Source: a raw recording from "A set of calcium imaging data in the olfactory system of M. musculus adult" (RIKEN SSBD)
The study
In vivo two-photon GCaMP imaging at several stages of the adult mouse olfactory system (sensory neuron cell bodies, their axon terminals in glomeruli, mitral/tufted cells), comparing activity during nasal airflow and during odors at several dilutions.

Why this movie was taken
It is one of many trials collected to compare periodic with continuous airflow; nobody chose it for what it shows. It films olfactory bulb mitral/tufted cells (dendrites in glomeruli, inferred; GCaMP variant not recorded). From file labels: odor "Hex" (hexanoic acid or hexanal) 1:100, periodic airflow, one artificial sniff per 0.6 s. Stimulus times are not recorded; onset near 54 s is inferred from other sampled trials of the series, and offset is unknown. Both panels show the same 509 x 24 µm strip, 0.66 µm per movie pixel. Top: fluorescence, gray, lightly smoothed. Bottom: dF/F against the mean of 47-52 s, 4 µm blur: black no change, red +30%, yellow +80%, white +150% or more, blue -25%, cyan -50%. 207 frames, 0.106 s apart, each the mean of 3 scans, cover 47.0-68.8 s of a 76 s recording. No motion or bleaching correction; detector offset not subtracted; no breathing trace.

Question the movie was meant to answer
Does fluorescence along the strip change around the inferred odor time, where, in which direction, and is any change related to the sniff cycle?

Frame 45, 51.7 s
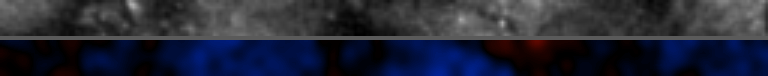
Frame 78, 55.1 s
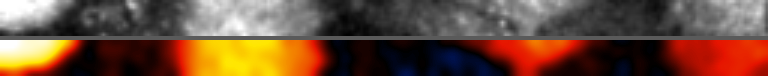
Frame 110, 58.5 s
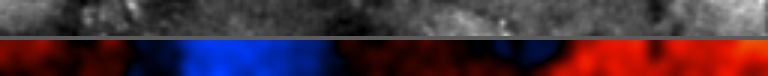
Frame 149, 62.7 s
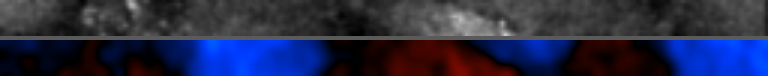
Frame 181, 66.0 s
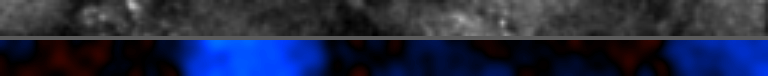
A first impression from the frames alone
Odor transients come about 0.1 s earlier in the sniff than the airflow swing of the same dendrites. Seen: ten transients at the 0.60 s period, shifted about 0.1 s earlier relative to the pre-odor swing, while the bright patch keeps its phase and so serves as an internal clock. The notes report the same shift in the second periodic trial. Inference: odor drives these sensory neurons to threshold sooner than airflow alone, so phase could carry odor information. A faster rise of a larger transient could contribute to the apparent advance.

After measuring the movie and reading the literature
Odor moves glomerular pulses earlier within each sniff
In a mouse smell center, two patches that pulse weakly with each puff of air pulse more strongly, and about 0.06-0.11 s earlier in the 0.6 s cycle, once odor is added, while a neighboring patch that barely responds to the odor keeps its timing.

The deciding test cannot be run: no trace says when air or odor reached the nose. So the timing change is seen, and its cause is not.

Before odor, several glomerular patches brighten and dim with each 0.6 s artificial sniff. When odor comes, the far-end patch and its neighbour switch to ten large transients at the same period. In the far-end patch, 10 of 10 odor cycles in one trial and 9 of 9 in the other fall earlier than every pre-odor cycle. In the neighbour it is 9 of 9 in one trial; in the other, one stray pre-odor cycle makes it 0 of 10, although all ten precede the remaining eleven pre-odor cycles. Against the bright patch, the far end advances 102 and 106 ms and the neighbour 62 and 70 ms. The first reader's 0.1 s fits the first patch and overstates the second.

The bright patch is a good but imperfect clock: it reacts a little to the odor, yet its mean phase moves by 7 ms or less. The return after odor is also imperfect. The far end stays early for several cycles, and the neighbour in one trial overshoots to later than before odor.

Averaging three scans per frame does not create the shift: simulated shifts, including none, come back to about 1 ms. Motion at the sniff period is at most 0.04 pixel. A larger calcium transient alone gives up to 24 ms in the models tried, a minor part for the far end, possibly up to a third for the neighbour.

Two causes remain. Odor may drive these glomeruli earlier in the sniff than air does (about 0.55), or the apparatus may deliver odor ahead of the air pulse (about 0.4). With continuous airflow, odor responses still pulse at about 1.66 Hz, so odor has its own pulsing. The reader's account, sensory neurons reaching threshold sooner, is untested: the record infers mitral/tufted dendrites. A simple form of it also fares poorly, since the neighbour's advance shrinks while its transients grow. One odor at one dilution cannot show a code.

The nearest paper I opened reports putative mitral cells spiking about 62 ms earlier during excitatory odors, tufted cells not (PMC7378796). The likely source paper, not opened, is summarised elsewhere as showing odors shifting the phase of airflow-driven oscillations. Nothing is established as new. An order swap between the two patches with airflow mode, 15 of 16 against 15 of 15 cycles, may be simple summation.

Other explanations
1. Delivery timing: odor pulses with a fixed lead over the airflow pulse. For: with continuous airflow the odor responses of far end and neighbour still pulse at 1.659-1.671 Hz; the mid patch leads the neighbour by 40-59 ms in all 4 movies, an order that does not need the airflow rhythm. Against being all: the far-end patch and neighbour shift by different amounts and swap order between airflow modes, though each patch mixes odor with its own airflow component, so a common lead could still give unequal shifts. Not testable without traces. Main cause: about 0.4.
2. Larger transient rising faster. Gain-only indicator models over a parameter grid shift the fundamental by at most 6 ms at about 3-fold amplitude and 18 ms at about 7-fold, and the peak by 8 and 24 ms; seen, 102-106 and 62-70 ms. So it could supply up to about a quarter to a third of the neighbour's shift, little of the far end's. Model indicator, not the unknown variant. Main cause: about 0.03.
3. Motion, averaging, frame timing, excerpting: tested and too small. About 0.02.
Sensory latency and relief from bulb inhibition cannot be separated here.

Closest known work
Nearest opened: PMC7378796. Putative mitral cells in anesthetized mice spike at 206.7 ms instead of 268.6 ms after inhalation during excitatory odors, more so with higher evoked rate; putative tufted cells do not shift (160 vs 150 ms). Same direction and similar size; differs in being single-cell spikes, not patches of glomerular calcium.
Iwata et al. 2017 (no PMC id, not opened; known through PMC12506969, passages opened): the same phenomenon in general form.
PMC6597857 (passages opened): artificial inhalation, two-photon; clean-air responses too rare to compare latencies.
PMC8059884 (passages opened): input latencies specific to glomerulus and odor.
Left as new: nothing established; only the size in these two patches and the order swap in novel_case.

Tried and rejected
- Gain-only indicator model: too small, though not negligible for the neighbour.
- Sampling and 3-scan averaging, motion: too small.
- Clipping: none in the neighbour.
- Drift between an odor rhythm and the airflow rhythm: frequencies of the two windows overlap. Far-end shift in three odor chunks: -89, -105, -109 ms (trial 23) and -104, -106, -97 (trial 24), with no common trend.
- Advance growing with response size: neighbour peaks grow over the first cycles, but its per-cycle shift shrinks (-91 to -51 ms and -124 to -70 ms, first to last). This goes against a simple 'stronger is earlier' threshold account.
- Mid patch (-0.26 to -0.28 s): weak swing on a steep transient, not used. The V-shaped region (-77 and -71 ms) lies on a border and loses amplitude, not counted.

